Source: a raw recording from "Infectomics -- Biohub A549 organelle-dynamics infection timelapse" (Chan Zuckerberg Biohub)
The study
Live A549 human lung adenocarcinoma cells carrying a fluorescent organelle reporter and a viral-infection sensor were imaged in 3D over time on the Mantis label-free and light-sheet microscope, to follow organelles with and without flavivirus infection.

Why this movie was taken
It is one of 8 dengue fields (MOI 5; this one is from well C2) filmed with this marker, beside 8 uninfected fields; nobody chose it for what it shows. Top panel: light-sheet fluorescence, green = TOMM20 (mitochondria), magenta = mCherry infection sensor. From general knowledge, not the record, such sensors are anchored in the endoplasmic reticulum and move to the nucleus once cut by the viral protease. Bottom panel: label-free phase of the same field, one plane. 125 frames, 10 min apart, 4 to 24.67 h after infection (taking the archive's 'hours post perturbation' as the first frame); 0.185 µm per pixel. Virus was added before filming. Frame 15 is empty and shown black. Fluorescence is a projection that may not span the cells' whole depth, with fixed contrast and gamma 0.7; the brightest parts can saturate. Bleaching, drift and focus are uncorrected.

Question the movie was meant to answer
Do sensor location, mitochondria and cell shape change over these hours, and if so when and in which cells?

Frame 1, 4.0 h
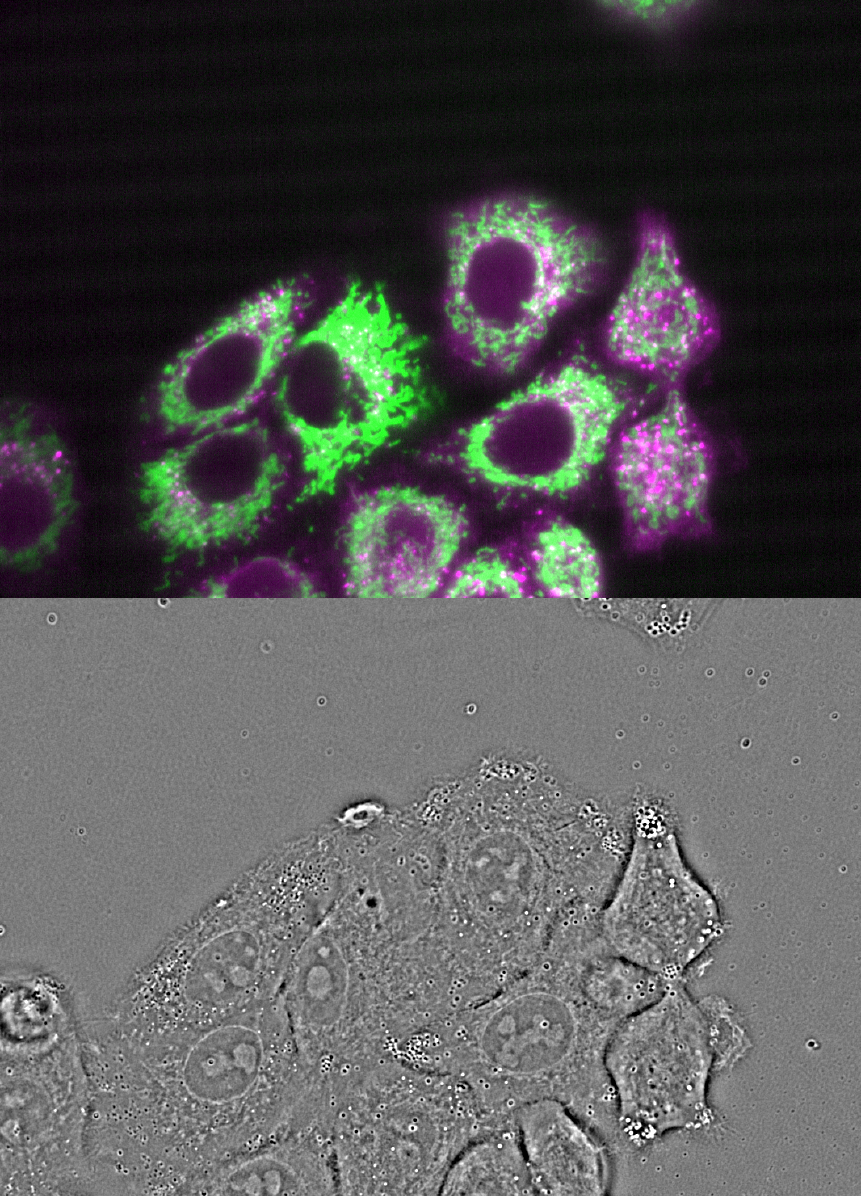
These are A549 lung epithelial cells growing as a flat island with a free edge. TOMM20, part of the import gate in the outer mitochondrial membrane, outlines their mitochondria, and the mCherry sensor reports infection. In other work, dengue enters by endocytosis, translates its RNA at the ER and builds replication sites in ER membrane. If the sensor is of the usual type, the viral NS2B-NS3 protease would cut it off the ER there and mCherry would move into the nucleus. Dengue has been reported both to elongate and to fragment mitochondria, so shape changes could go either way.

At 4 h no cell shows clear sensor activation: nuclei hold only a faint, even mCherry haze, no stronger than the cytoplasm. This fits too little protease so far, but cannot show which cells the virus has entered. The bright mCherry puncta are probably lysosomes or sensor aggregates, since mCherry resists acid degradation.

The spread cells look healthy, with smooth nuclear outlines, distinct nucleoli and threadlike mitochondria around the nucleus. One cell has far brighter TOMM20, probably from higher reporter expression, and saturation hides its network. Two compact, thicker cells at the island's margin, joined by a narrow contact and possibly recent sisters, have more granular mitochondria and many puncta. That difference already exists, so it is a baseline rather than a response seen here.

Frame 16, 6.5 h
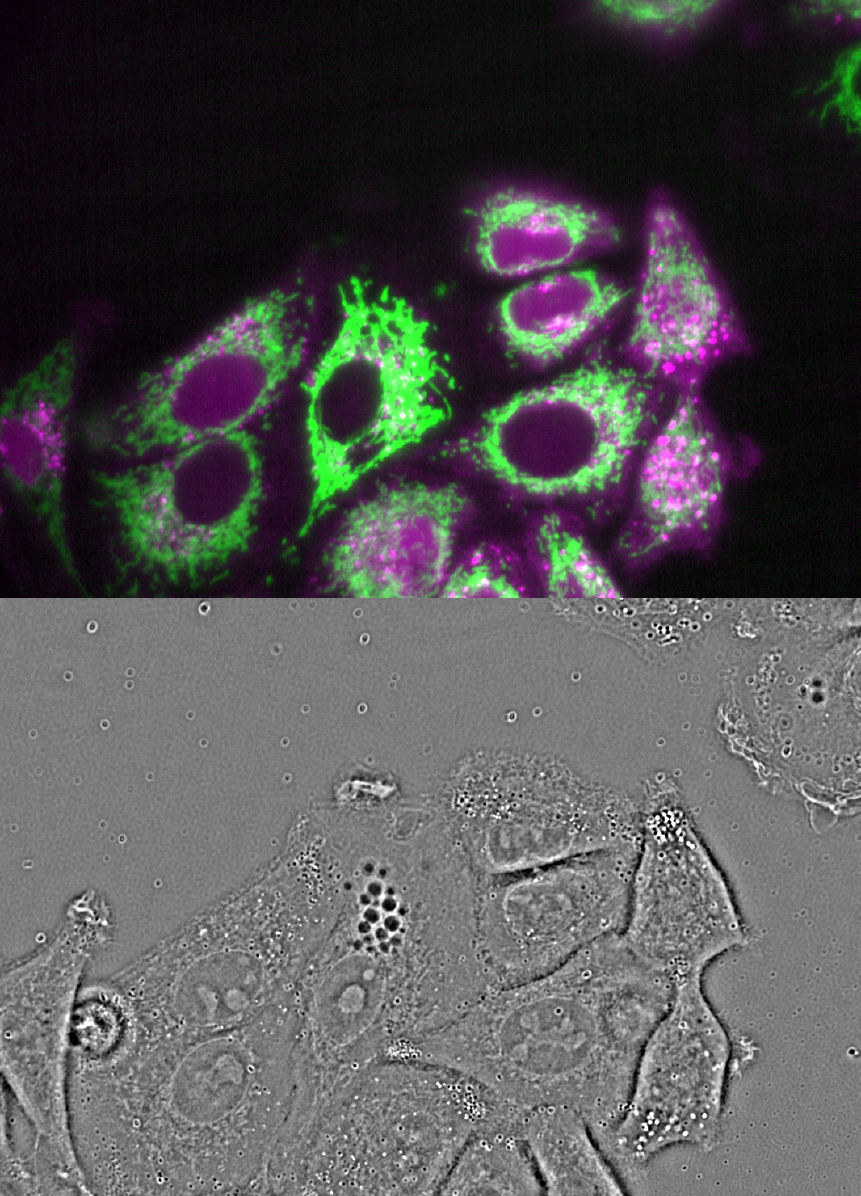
One spread cell has gone through mitosis. By 5.3 h its nucleoli have faded and mCherry has gathered beside the nucleus. It is a sphere held by retraction fibres at 5.7 h, two daughters by 6.0 h, and by 6.5 h both are flattening with re-formed nuclei. Its mitochondria were scattered through the rounded cell, then regrouped around each daughter nucleus; in other cells CDK1-driven DRP1 fission does this, so it need not be viral.

Both daughter nuclei now hold more mCherry than the mother's did. Protease-cut sensor is possible, but protein trapped as the envelope re-formed, or the daughters' thickness, could also explain it. The upper cell of the pair left of the bright-TOMM20 cell shows a weaker nuclear rise without dividing, a better candidate to watch.

The bright-TOMM20 cell fills with phase-dark vacuoles, from a couple to about a dozen, that leave gaps in its mitochondrial network. Ruffling at the nearby free edge suggests macropinosomes, though swollen endosomes would look similar.

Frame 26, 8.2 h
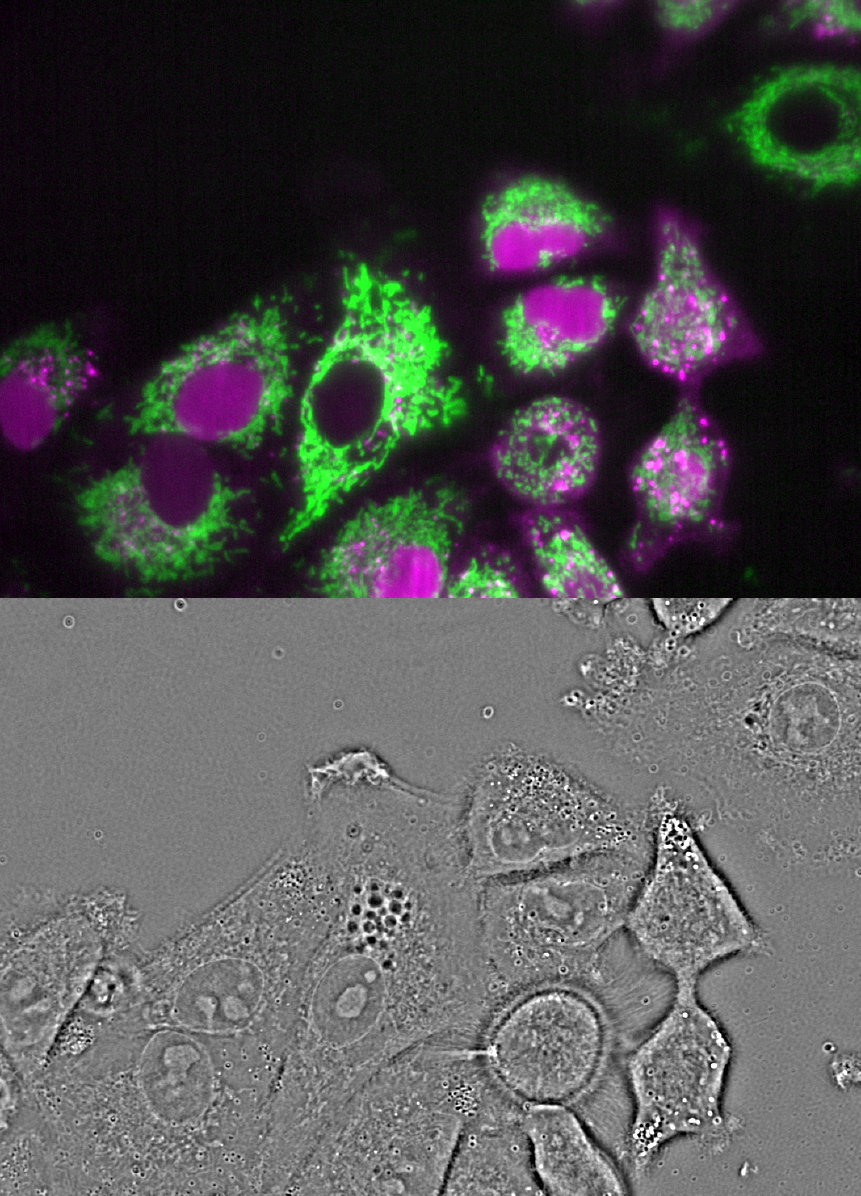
The sensor response is now diverging between cells, as expected if protease is accumulating at different rates. mCherry keeps rising in both daughter nuclei and, without division, in the large cell at the island's lower edge, whose nucleus stands out by 7.3 h. The upper cell of the left pair nearly doubles its nuclear mCherry since 6.5 h, the leftmost cell gains less, and the lower cell of the pair only begins to rise. The bright-TOMM20 cell and a cell crawling in from the upper right keep dark nuclei.

The daughters' continued rise, with less perinuclear mCherry, points to import of cleaved sensor rather than trapping at envelope re-formation. Uninfected cells carrying the sensor keep dark nuclei over the same hours, so the rise depends on infection. A similar ER-anchored dengue sensor began moving to nuclei at about 8 h, with no rise in mock cells [PMC9640912].

The spread cell below the daughters enters mitosis abruptly after 7.8 h, rounding on retraction fibres with its mitochondria in short pieces around a central clearing, probably the spindle and chromosomes. Its nucleus was dim beforehand, so its daughters will test whether division alone loads nuclei with mCherry. Cells with bright nuclei show no shared mitochondrial change yet.

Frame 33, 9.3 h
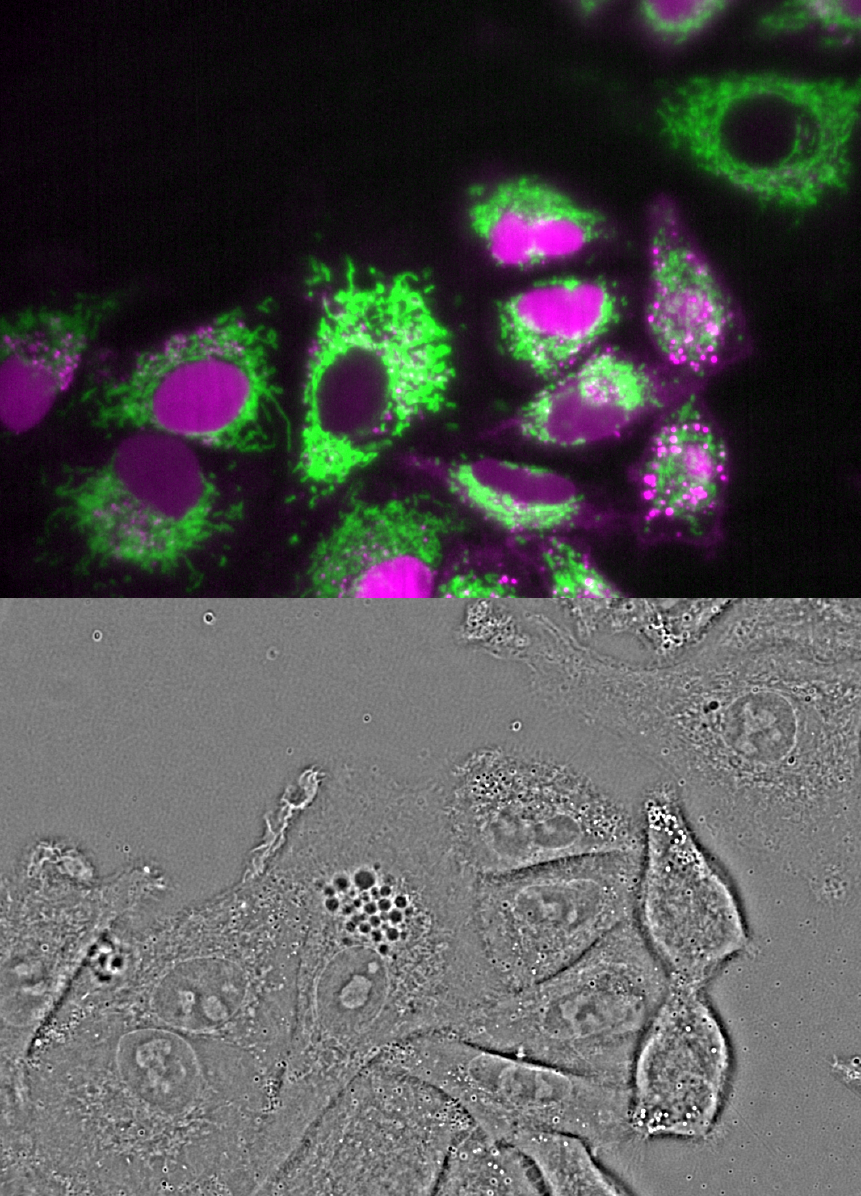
The second division shows freed sensor passing through mitosis into daughter nuclei. The rounded cell elongates and furrows by 8.3 h, is two cells by 8.5 h, and by 9.3 h both daughters are flat, with mitochondria regrouped beside re-formed nuclei. These nuclei hold a moderate, even mCherry haze, about one and a half to two times the mother's, and it changes little after 9.0 h. The mother's nucleus had already begun to rise before she rounded, and an uninfected cell that divided in a control field left its daughters as dark as itself. Re-import of a small pool freed before division therefore explains the haze better than mitosis alone. Half an hour after dividing, the first pair held only slightly more; most of its present excess came later.

The first pair and the lower-edge cell continue to brighten toward saturation without dividing again, and both nuclei of the left pair rise, the lower one slightly. The bright-TOMM20 cell's nucleus stays dark until about 9 h and has barely begun to rise, while its vacuoles grow to about twenty. An uninfected spread cell with a ruffling margin carries similar phase-dark vacuoles, so they need not be viral.

In the lower compact cell, mCherry puncta become larger and brighter, perhaps through fusion of lysosomes or growing aggregates. Mitochondria still show no change shared by cells with bright nuclei.

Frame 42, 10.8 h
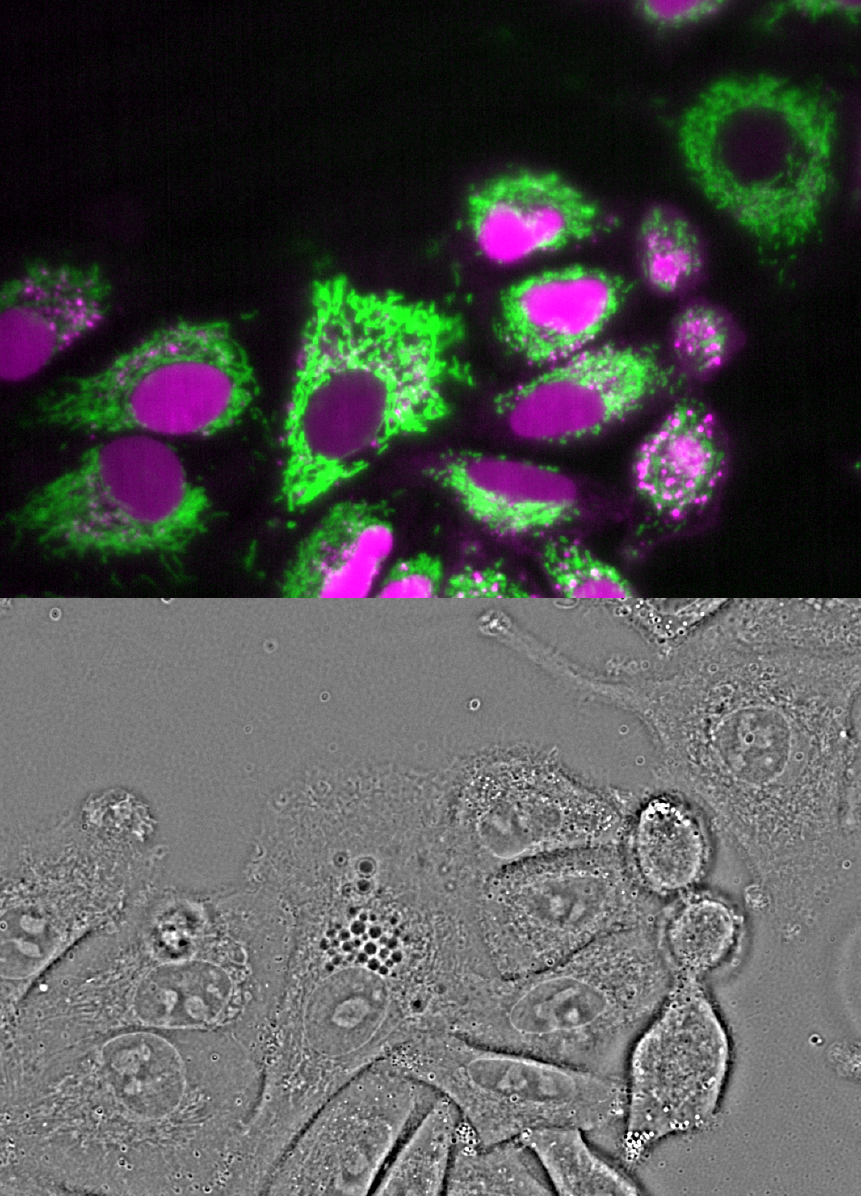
The sensor-bright cell at the island's lower edge divides, showing that its nuclear mCherry is a soluble, import-competent pool. By 9.5 h the cell is a sphere with mCherry spread among its mitochondria, as expected once the nuclear envelope has broken down. It has split by 9.8 h, and by 10.0 h mCherry is regathering in the daughter nuclei, which are bright by 10.3 h. Re-import of already freed sensor explains this speed better than new cleavage. Strong sensor activation evidently does not block mitosis at this stage.

The upper compact cell rounds by 10.3 h and divides by 10.7 h, sharing its puncta between two daughters. The upper one then gathers mCherry centrally, perhaps in its new nucleus.

The second pair's nuclei, level between 9.0 and 9.3 h, now brighten by about half; continuing protease action fits this better than a fixed mitotic contribution. The left pair's lower nucleus rises similarly, and the bright-TOMM20 cell's nucleus, though still dim, doubles since 9.3 h, so this cell too now looks infected. The upper-right cell's nucleus stays dark. Bright-nucleus cells still share no mitochondrial change.

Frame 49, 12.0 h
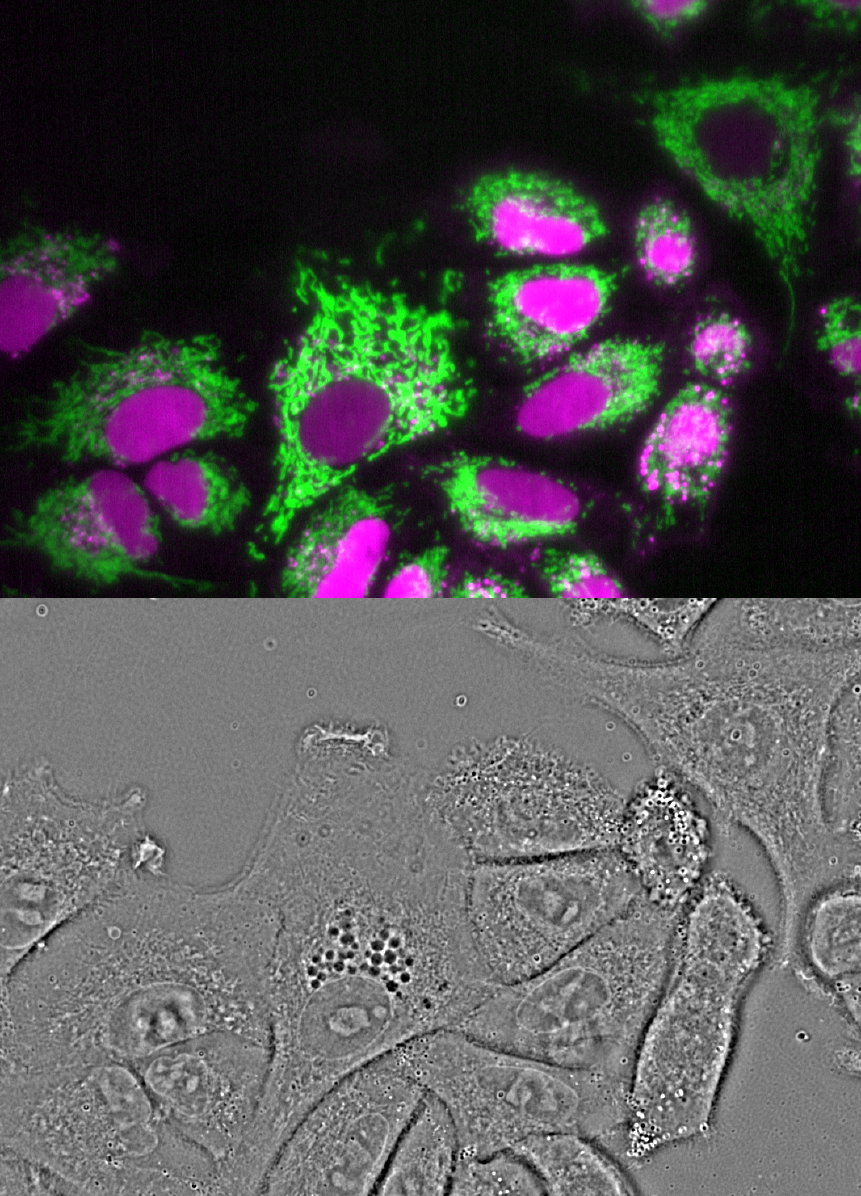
Another division adds to the comparison of mitosis with sensor cleavage. In the lower cell of the left pair, nucleoli are gone by 11.0 h. The cell rounds up on retraction fibres by 11.2 to 11.3 h, with its mitochondria around a central clearing, and is two flattening daughters by 11.7 h. By 12.0 h their re-formed nuclei hold moderate mCherry, slightly above the mother's. That matches the second pair's start and fits re-import of a small freed pool rather than a burst of cleavage.

The upper compact daughter now has a distinct mCherry-filled nucleus, confirming my guess, but it stays rounded and its surface becomes densely granular or blebbed. That could be slow re-spreading or early stress; its retained mitochondria and nucleus give no sign of lysis. Its sister lies against the lower compact cell, whose central mCherry also rises.

The bright-TOMM20 cell extends a ruffling lamella, sending mitochondrial threads toward it, while its vacuoles persist. The upper-right cell polarises and keeps a dark nucleus. Bright-nucleus cells still share no mitochondrial change.

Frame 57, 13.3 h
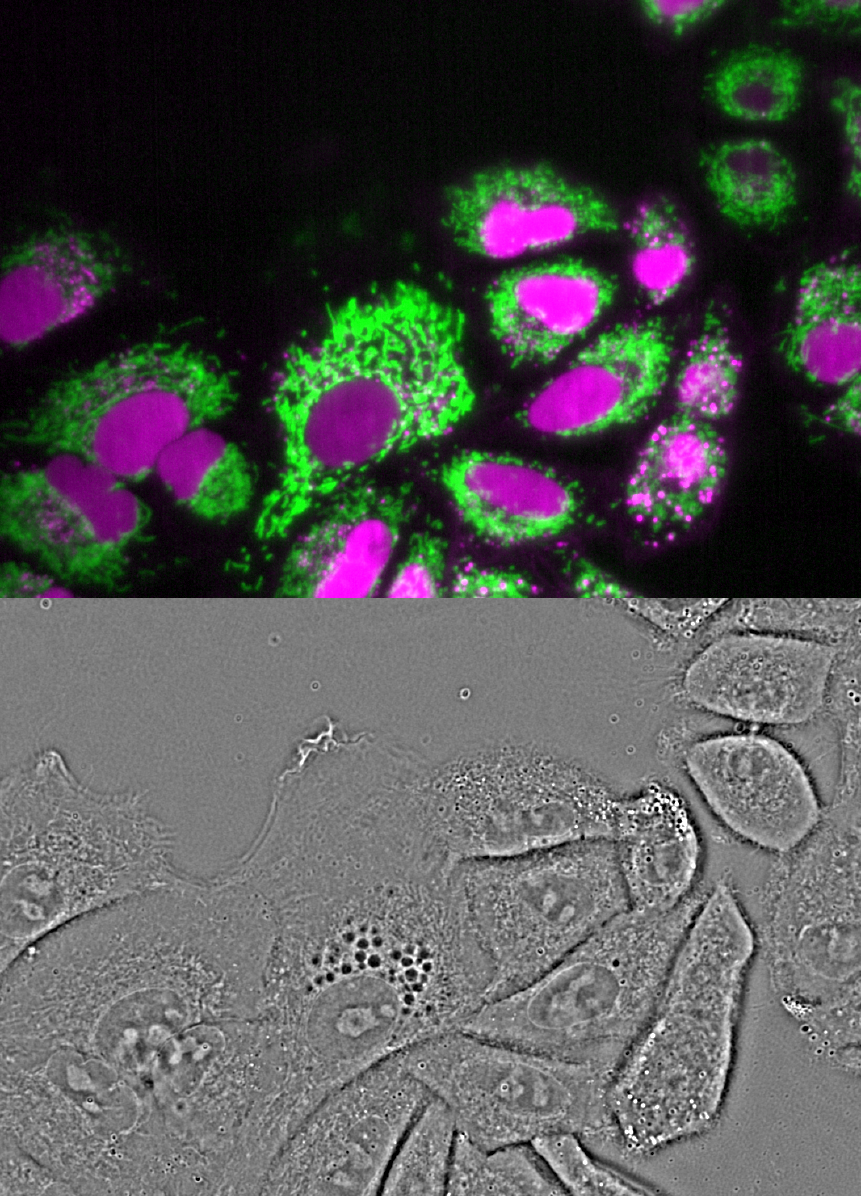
The upper-right cell, whose nucleus had stayed dark, now divides, a cleaner control for mitotic loading. It is a sphere by 12.5 h and two cells by 12.7 h, and by 13.3 h both daughters are re-spreading with only a faint mCherry haze in their nuclei. Envelope breakdown and reassembly therefore need not load nuclei when little sensor has been freed, which supports re-import of an existing pool in the brighter daughters.

The upper compact daughter loses most of its granular surface, flattens and shows a clear nucleus, so slow re-spreading now fits better than early stress.

In the left group, the two recent daughters' nuclei crowd against the upper cell's nucleus, and a granular body, perhaps engulfed debris, lies over the junction and hides part of the borders. Each nucleus keeps its own mitochondrial territory and its own mCherry level: the upper and right-hand nuclei are similar, but the left-hand one holds only about 60% as much and is not catching up. Overlapping neighbours explain this; nothing shows a shared cytoplasm.

The bright-TOMM20 cell's mitochondrial threads withdraw from its still-spread lamella and its network breaks into shorter pieces than at 10.8 h, while its vacuoles persist and its nucleus brightens further. Neighbours with bright nuclei do not share the withdrawal.

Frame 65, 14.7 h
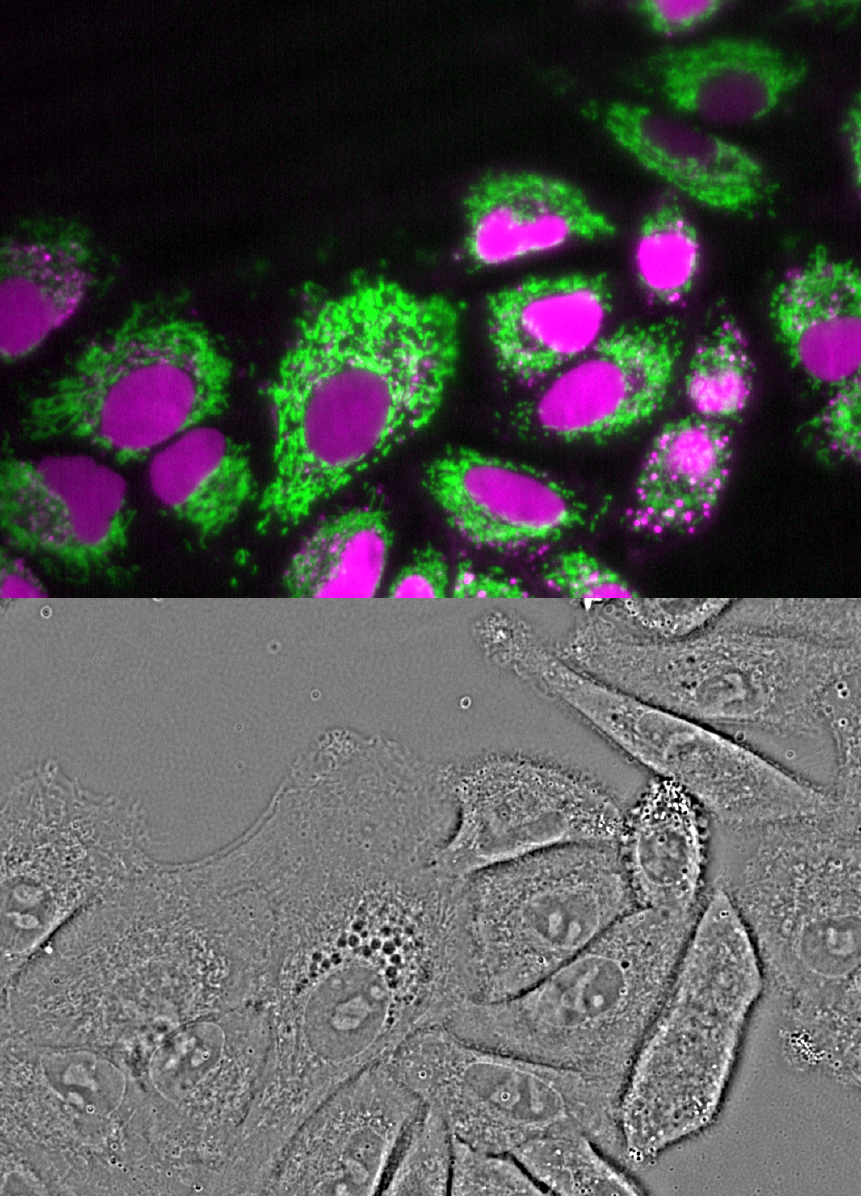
Freed sensor keeps accumulating in some infected-looking cells: the second pair's nuclei and the bright-TOMM20 cell's nucleus gain mCherry steadily, as continuing protease cleavage would predict. The left group has instead levelled off, so accumulation does not run on equally everywhere. The upper-right daughters lag. They elongate into migrating cells, the lower one pushing a long protrusion into open space, and the bright midbody-like spot between them disappears after 14.0 h, probably abscission. Their nuclei stay dim.

The upper compact daughter blebs again from 13.8 h and stays granular as its nucleus fills with mCherry, so my 13.3 h reading of simple re-spreading now looks too reassuring. Stress or early death is possible, but its nucleus remains intact and it has not lysed.

In the left group, the right-hand daughter's nucleus draws away from the upper cell's, with a separate mitochondrial territory behind each.

The upper first-pair cell retracts part of its margin around a still-lobed nucleus. The bright-TOMM20 cell's mitochondria are shorter and more curled than in the first hours. Networks of the sensor-bright first and second pairs have shortened too, but so have those in uninfected fields by this time, so the change cannot be credited to the virus.

